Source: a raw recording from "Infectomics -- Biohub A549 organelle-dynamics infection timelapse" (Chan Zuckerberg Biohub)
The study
Live A549 human lung adenocarcinoma cells carrying fluorescent organelle reporters are filmed on the Mantis light-sheet and label-free microscope, with or without virus, to collect organelle dynamics during infection. With this marker there are 8 uninfected fields (wells B1, B3) and 8 dengue fields (MOI 5; wells B2, C2).

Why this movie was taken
It is one uninfected control field, with no virus or vehicle added, for comparison with the dengue wells. Top panel: fluorescence, green = G3BP1, a cytosolic protein that gathers in stress granules. Magenta is the viral-sensor channel, but this well shows only background there, so its cells appear to lack the sensor. Bottom panel: label-free phase of the same field, one plane. 125 frames, 10 min apart, from 4.5 to 25.17 h after the plate's other wells were infected; 0.177 µm per pixel. Fluorescence is a projection that may not span the whole cell depth, shown at fixed contrast with gamma 0.7; the brightest parts can saturate. Bleaching, drift and focus are uncorrected. Fields of one well may overlap. The field was not chosen for any event.

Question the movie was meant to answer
Without virus, how do the G3BP1 signal's distribution and level, and the cells' shape, movement and number, behave over about 21 h, and does anything change?

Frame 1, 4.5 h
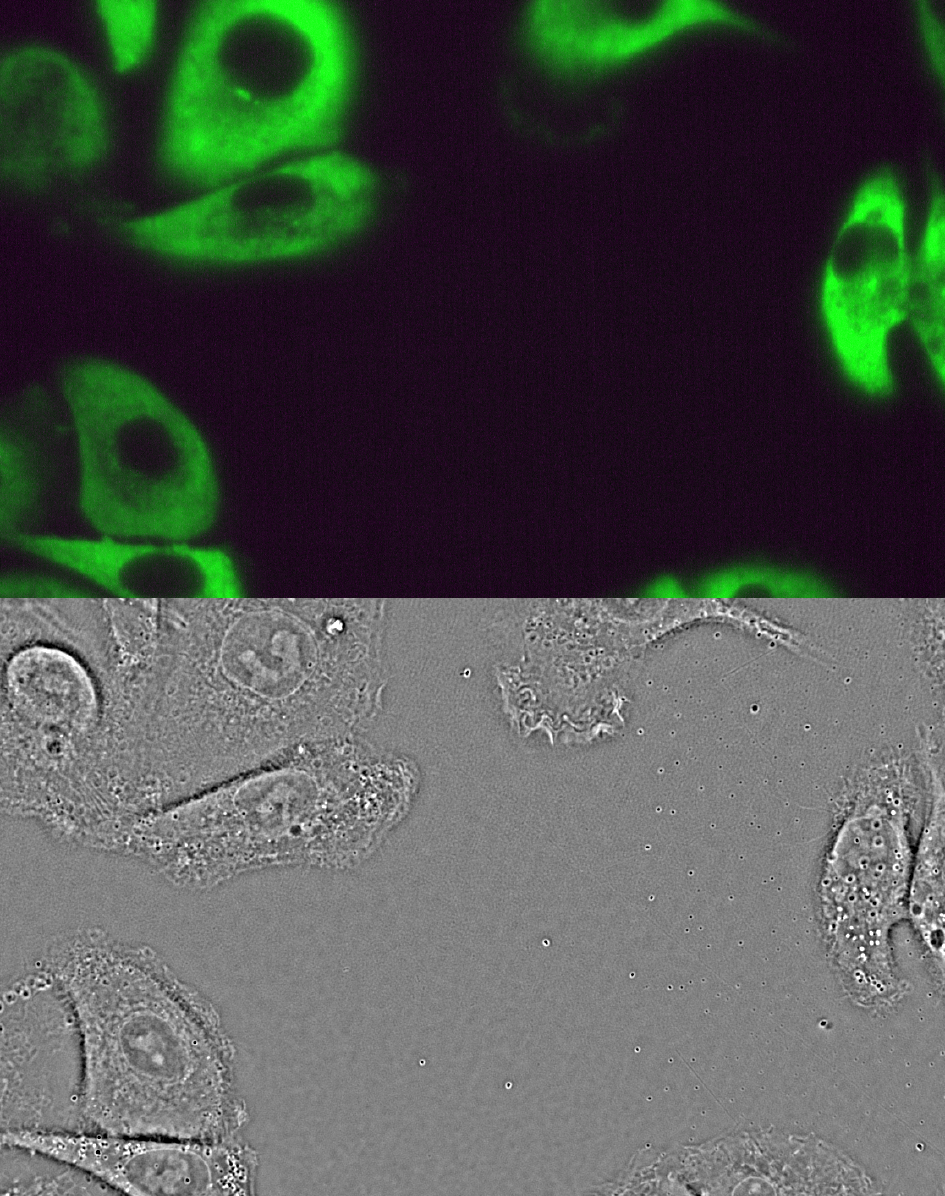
These A549 lung adenocarcinoma cells are sparse, adherent and uninfected, and their G3BP1 is in its resting, dispersed state. G3BP1 binds RNA. In other work, when stress stalls translation initiation, the mRNA released from polysomes drives G3BP1 to condense with it into cytoplasmic stress granules, which dissolve on recovery (PMC10824102 for the mRNA release). Dengue is reported to block this response (PMC6613768), so this field shows how much the reporter and the cells change over about 21 h without virus.

At 4.5 h G3BP1 fills the cytoplasm smoothly and is excluded from nuclei, whose nucleoli stand out in phase. A few small bright spots sit beside the nucleus in the uppermost large cell, its spindle-shaped neighbour and, more softly, the right-hand cell; they are too few and too local to indicate a general stress response, and their identity is open. Reporter level differs severalfold between cells, probably reflecting expression and thickness, since thin lamellae look almost empty of signal.

The cells are polarised and probably motile: one at the upper edge spreads a ruffled lamella into open substrate while drawn out into a tapered process. The cell at the right is packed with vesicles or lipid droplets. A rounded cell at the upper left shows only a faint dip in G3BP1 where a nucleus should be; it is probably a thick interphase cell whose nucleus lies largely outside the imaged depth, although mitotic entry cannot be excluded from one frame.

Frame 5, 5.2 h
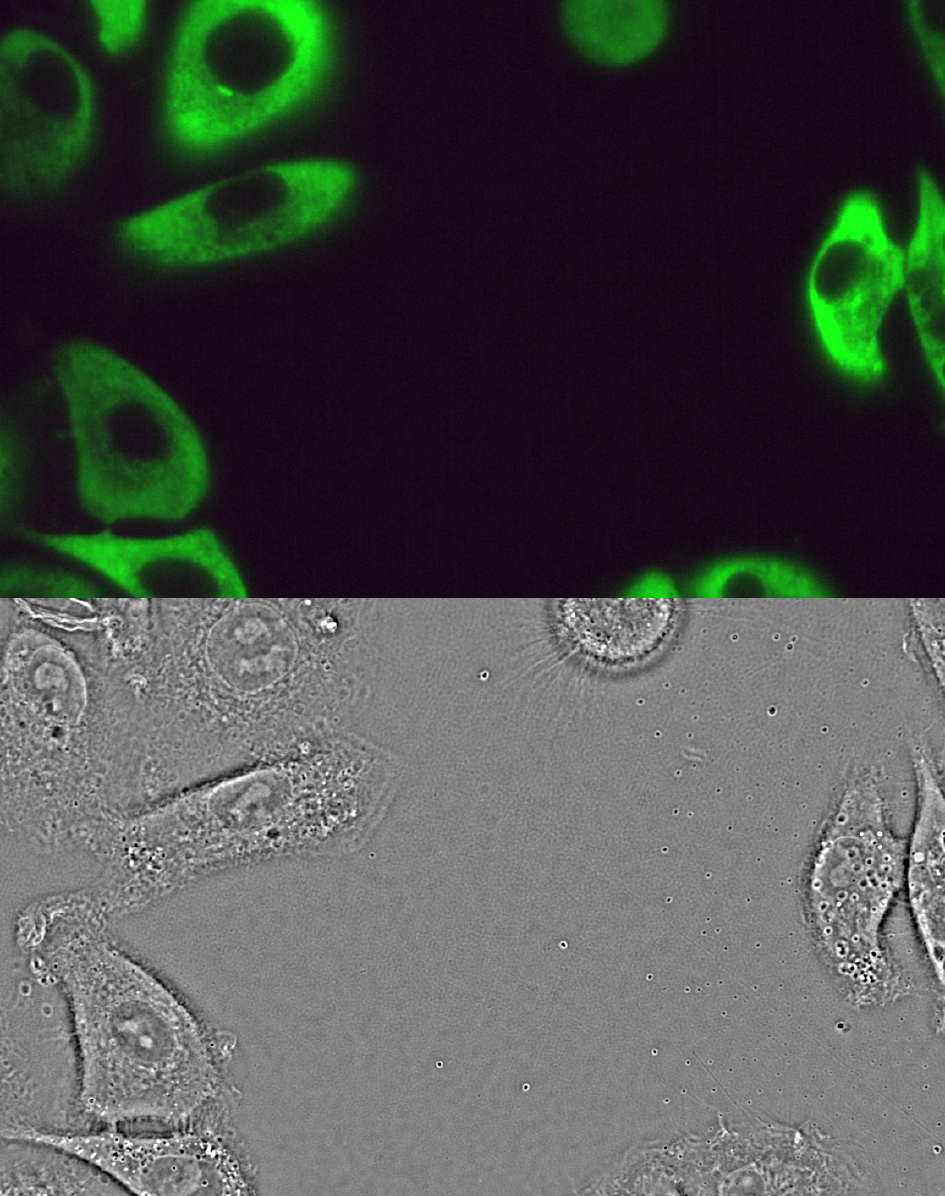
The spread cell at the upper edge has probably entered mitosis. It keeps a broad ruffled lamella through 4.7 h, narrows by 4.8 h with its nucleus still dark in G3BP1, then by 5.0 h pulls in and rounds up, leaving radiating retraction fibres still anchored to the substrate. By 5.2 h G3BP1 fills the visible part evenly with no nuclear void, as expected once the nuclear envelope breaks down and cytosolic protein mixes in. In other cells, mitotic rounding comes from adhesion disassembly and rising cortical tension; only division would rule out detachment, since part of this cell lies out of view.

The rounded upper-left cell shows a clear G3BP1-free nucleus with a nucleolus from 4.8 h, so it is a thick interphase cell.

Elsewhere the cells keep probing: a lamella beside the spindle-shaped cell spreads at 4.7 h, then curls up and withdraws. G3BP1 stays dispersed; the elongated perinuclear spot in the uppermost cell persists throughout, and no wave of granules forms.

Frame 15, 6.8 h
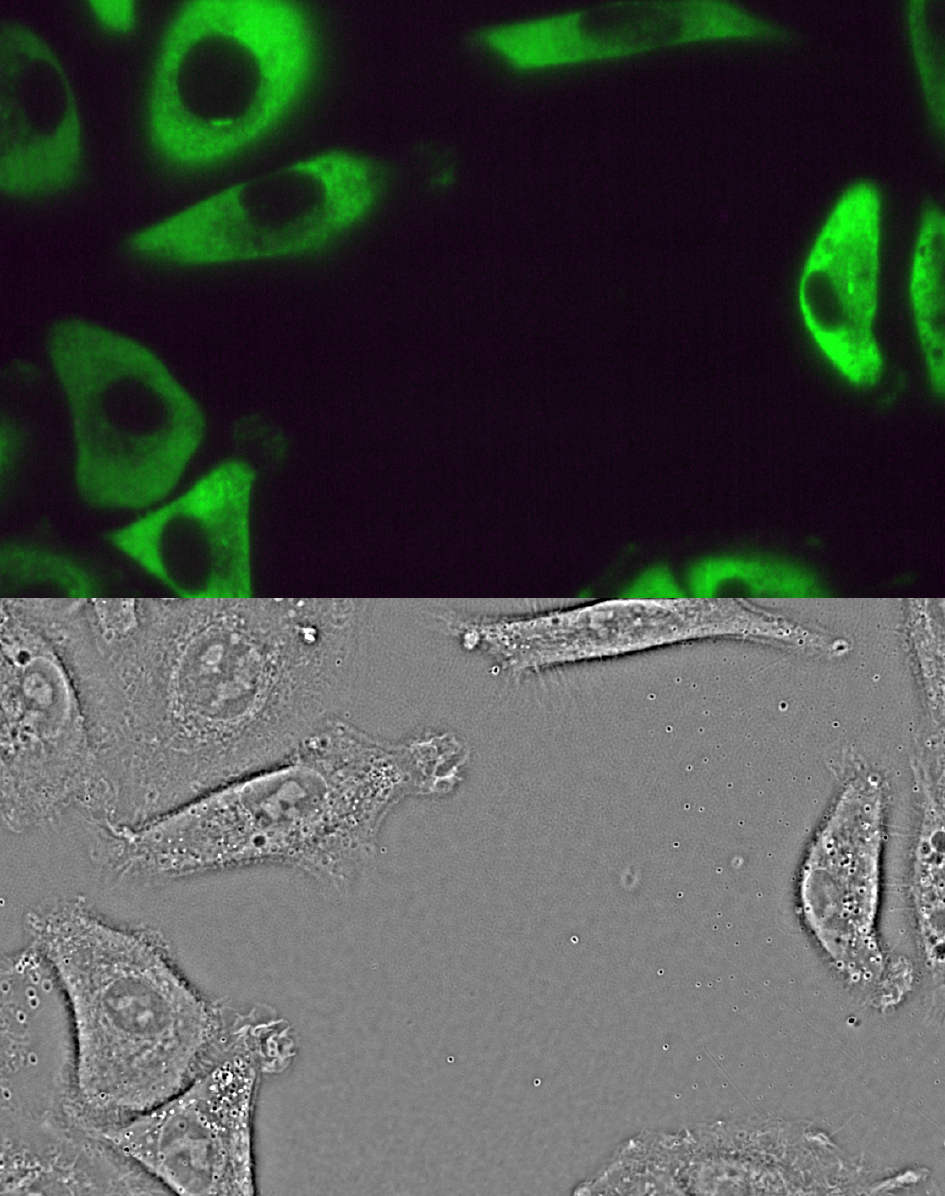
The upper-edge cell has left mitosis, which argues against the detachment alternative. It stays round through 5.5 h, blebs at 5.7 h and has flattened by 6.0 h, when a G3BP1-free nucleus is visible again. This fits a re-formed nuclear envelope that keeps the cytosolic protein out. Blebbing is common around cytokinesis in other cells, when cortical tension is high. Only one product is visible, so a sister probably lies beyond the field; cleavage itself was not seen. By 6.8 h this cell is elongated with a long tapered process.

Migration continues by competing protrusions. The spindle-shaped cell switches its ruffled front from one corner to another and back, probably shifting local actin assembly. The lower cell withdraws its long tail between 5.7 and 6.0 h and later raises a ruffle at its opposite side. The vesicle-rich cell breaks contact with its neighbour by 6.3 h.

Faint G3BP1 in the ruffles probably reflects thick, folded cytoplasm. Elsewhere G3BP1 stays dispersed through division and crawling, apart from the persistent perinuclear bar.

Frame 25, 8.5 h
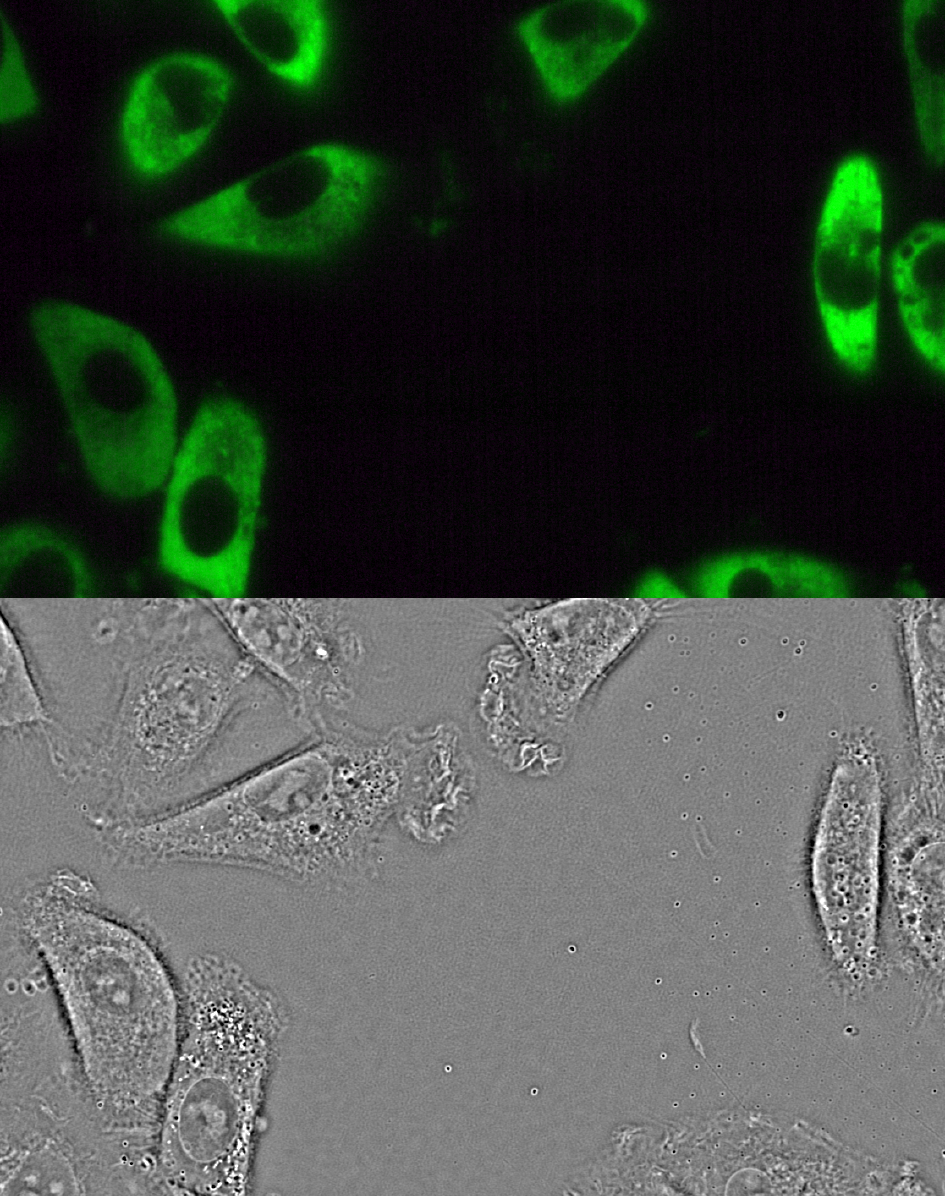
The uppermost large cell divides in full view, the first complete division in this field. At 7.3 h it is still spread, with an intact nucleus. By 7.5 h G3BP1 is already seeping into the nuclear area, so the envelope became permeable within about 10 min. By 7.7 h the cell has rounded on retraction fibres, and G3BP1 fills the former nuclear space around darker patches, probably chromosomes. By 8.0 h two blebbing bodies have separated; they smooth by 8.2 h and are flattened at 8.5 h, each with a G3BP1-free nucleus. Fast respreading probably reflects adhesions rebuilt along the retraction fibres.

The perinuclear bar outlasts the envelope: it breaks into small bright spots by 7.5 h, and one is still visible in the rounded cell at 7.7 h. None shows from 7.8 h or in the daughters at 8.5 h, so it may have dispersed during mitosis or left the imaged depth. G3BP1 otherwise returns to its diffuse state, so division itself leaves no lasting granules.

Between 8.2 and 8.5 h the upper-edge cell goes from elongated to compact, with a large ruffled lamella. The spindle-shaped cell again redirects its ruffle, and the lower cell replaces its narrow ruffle with a broad front.

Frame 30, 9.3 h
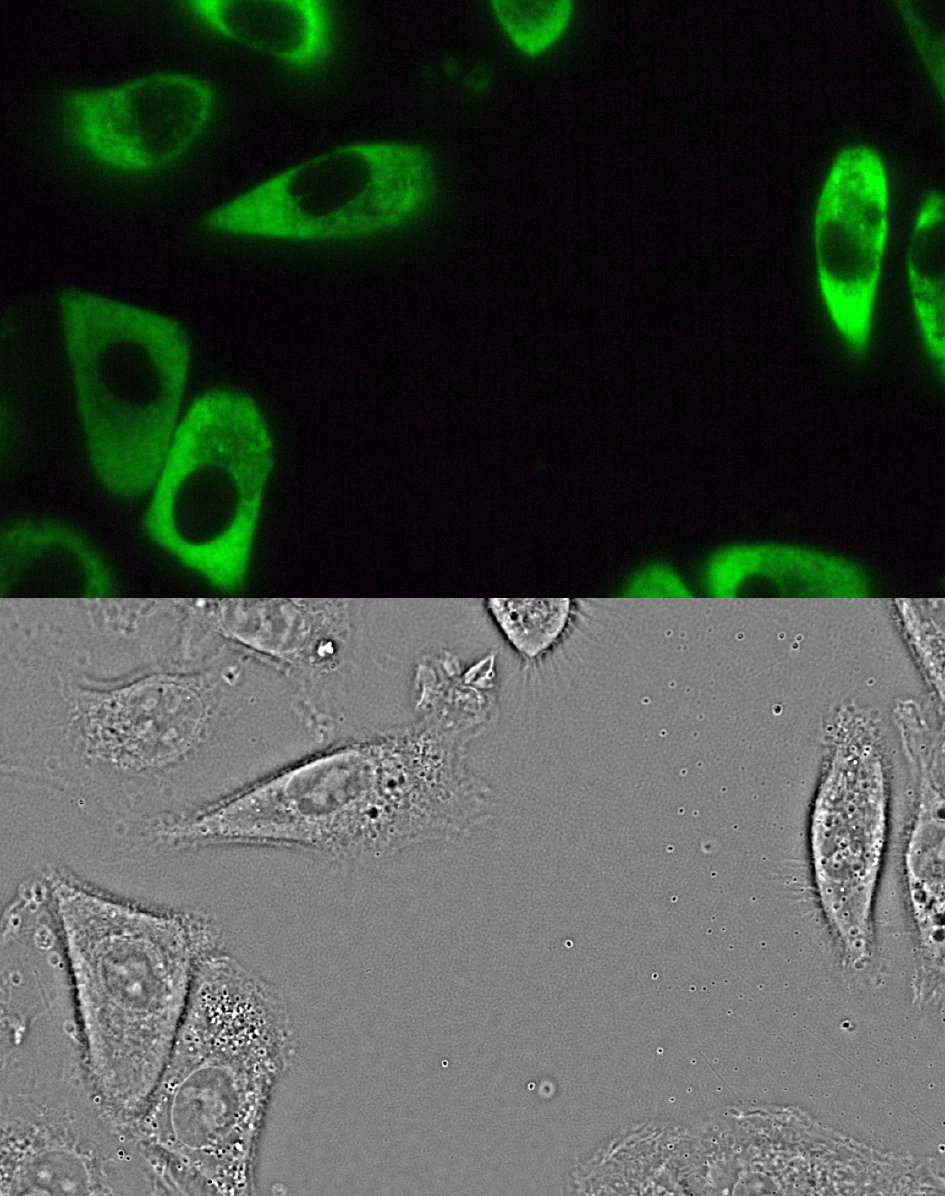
The cells keep crawling, and one encounter resembles contact inhibition of locomotion, in which touching protrusions collapse and the cells turn away. At 8.5 h the ruffles of the upper-edge cell and the spindle-shaped cell face each other across a narrow gap. At 8.7 h they meet, and by then the upper-edge cell has already lost its broad lamella and narrowed onto retraction fibres; it has largely left through the top by 9.3 h. Contact and collapse fall within one interval, so which came first is not resolved. The spindle-shaped cell rebuilds a broad front by 9.0 h and ruffles toward the vacated space. Because ruffles here also collapse without contact, the encounter may be coincidental.

The vesicle-rich cell ruffles on its free flank at 8.7 h, bulges that way with its nucleus, then re-elongates by 9.3 h, leaving retraction fibres. Its protrusion was probably not stabilised by lasting adhesions.

A small G3BP1 spot beside its nucleus, seen on and off since the start, shows again at 8.5–8.8 h but is not distinct at 9.2 h; a structure that recurs in one perinuclear place, moving in and out of the imaged depth, fits better than brief condensates. G3BP1 elsewhere stays dispersed. The visible cell count falls because cells leave the field; no death is seen.

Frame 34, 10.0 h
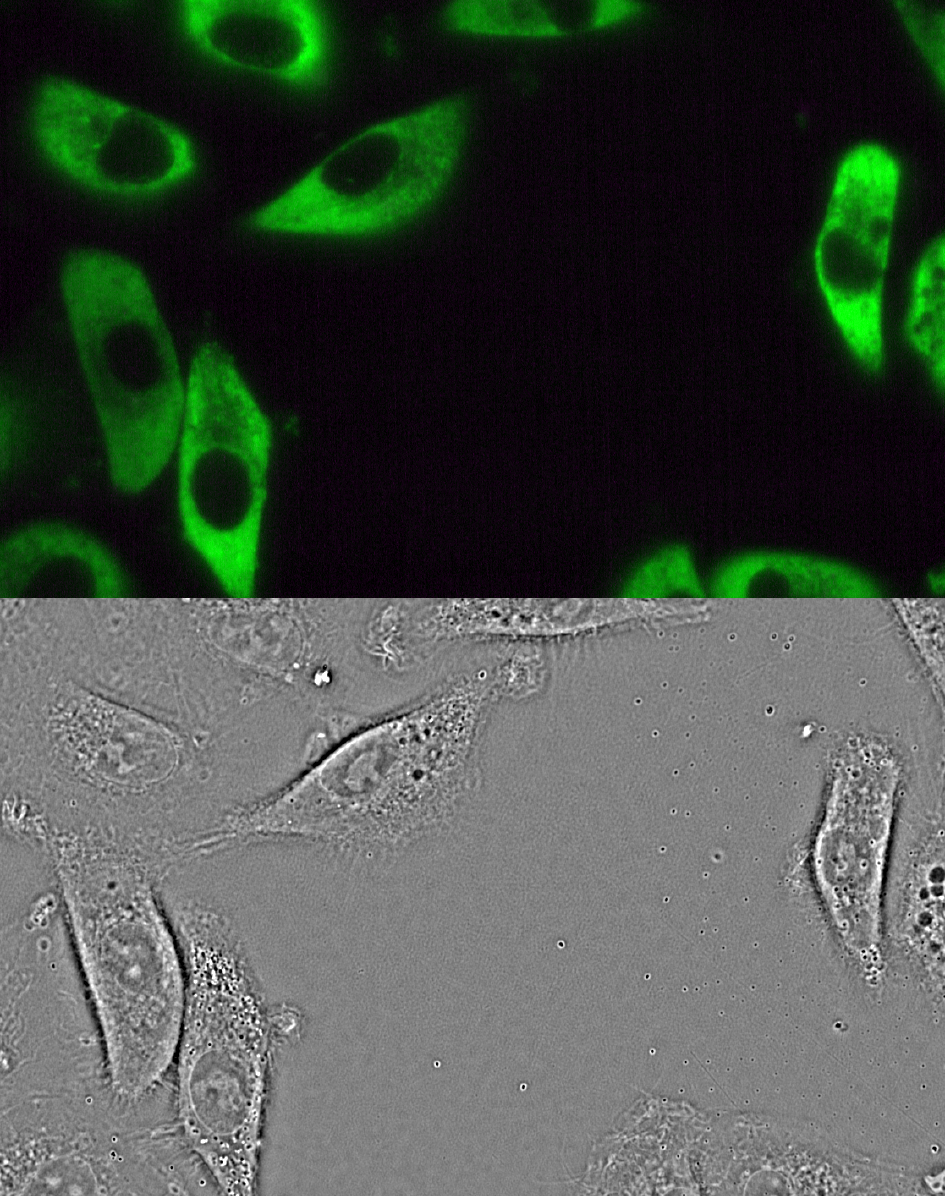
The cells keep crawling through cycles of protrusion and retraction, and one return weakens my contact-inhibition reading. The upper-edge cell spreads back along the field edge, lying elongated by 10.0 h with a ruffle facing the spindle-shaped cell. The spindle-shaped cell swings its front the same way and draws its tail forward, leaving fibres behind, so front protrusion and rear release are coupled into net movement. The bottom cell raises a ruffle at 9.5–9.7 h that soon flattens.

The two neighbours at lower left lengthen alongside each other. The dimmer one ruffles at its upper end, and a small G3BP1-free vacuole appears there at 9.8 h, but is not distinct in G3BP1 at 10.0 h. It may be a macropinosome, fluid trapped by a closing ruffle. Its vesicle-filled neighbour narrows and shifts its ruffle from tip to flank.

That cell keeps a tiny G3BP1 speck near its nucleus, but G3BP1 stays dispersed across the field, so vigorous remodelling does not trigger widespread granules.

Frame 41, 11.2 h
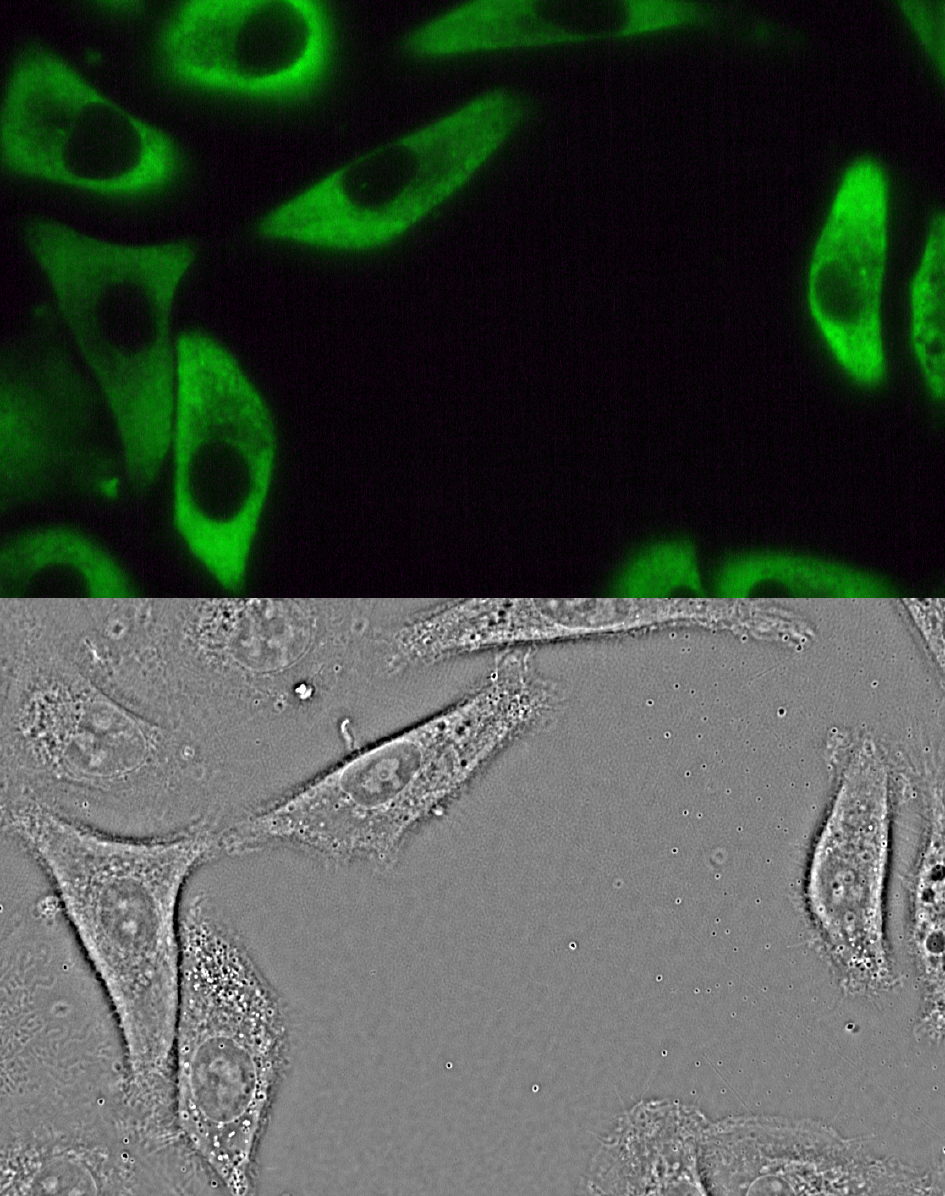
The dimmer lower-left cell is probably spreading under tension between new anchors. Its upper end squares off by 10.3 h, then draws into two corners joined by an inward-curving edge by 11.2 h. Such edges usually mean that actomyosin is pulling inward between adhesions at the corners. The cell lengthens at its lower end as its nucleus shifts toward the new front, and its G3BP1 looks fainter, probably because the cytoplasm thins.

The spindle-shaped cell loses its large ruffle between 10.3 and 10.5 h, then re-extends. By 11.2 h its tip appears to touch the upper-edge cell and its tail meets the dimmer cell's corner. The upper-edge cell keeps lengthening instead of collapsing, so contact inhibition is not a consistent response here.

The tiny G3BP1 speck within the spindle-shaped cell's nuclear void, seen repeatedly since about 7.2 h, is distinct again from 10.3 h; it is probably cytoplasm in a nuclear-envelope fold, because at 7.7–8.0 h it appeared as a notch joined to the nuclear rim. G3BP1 otherwise stays dispersed, and no cell divides or dies in view.

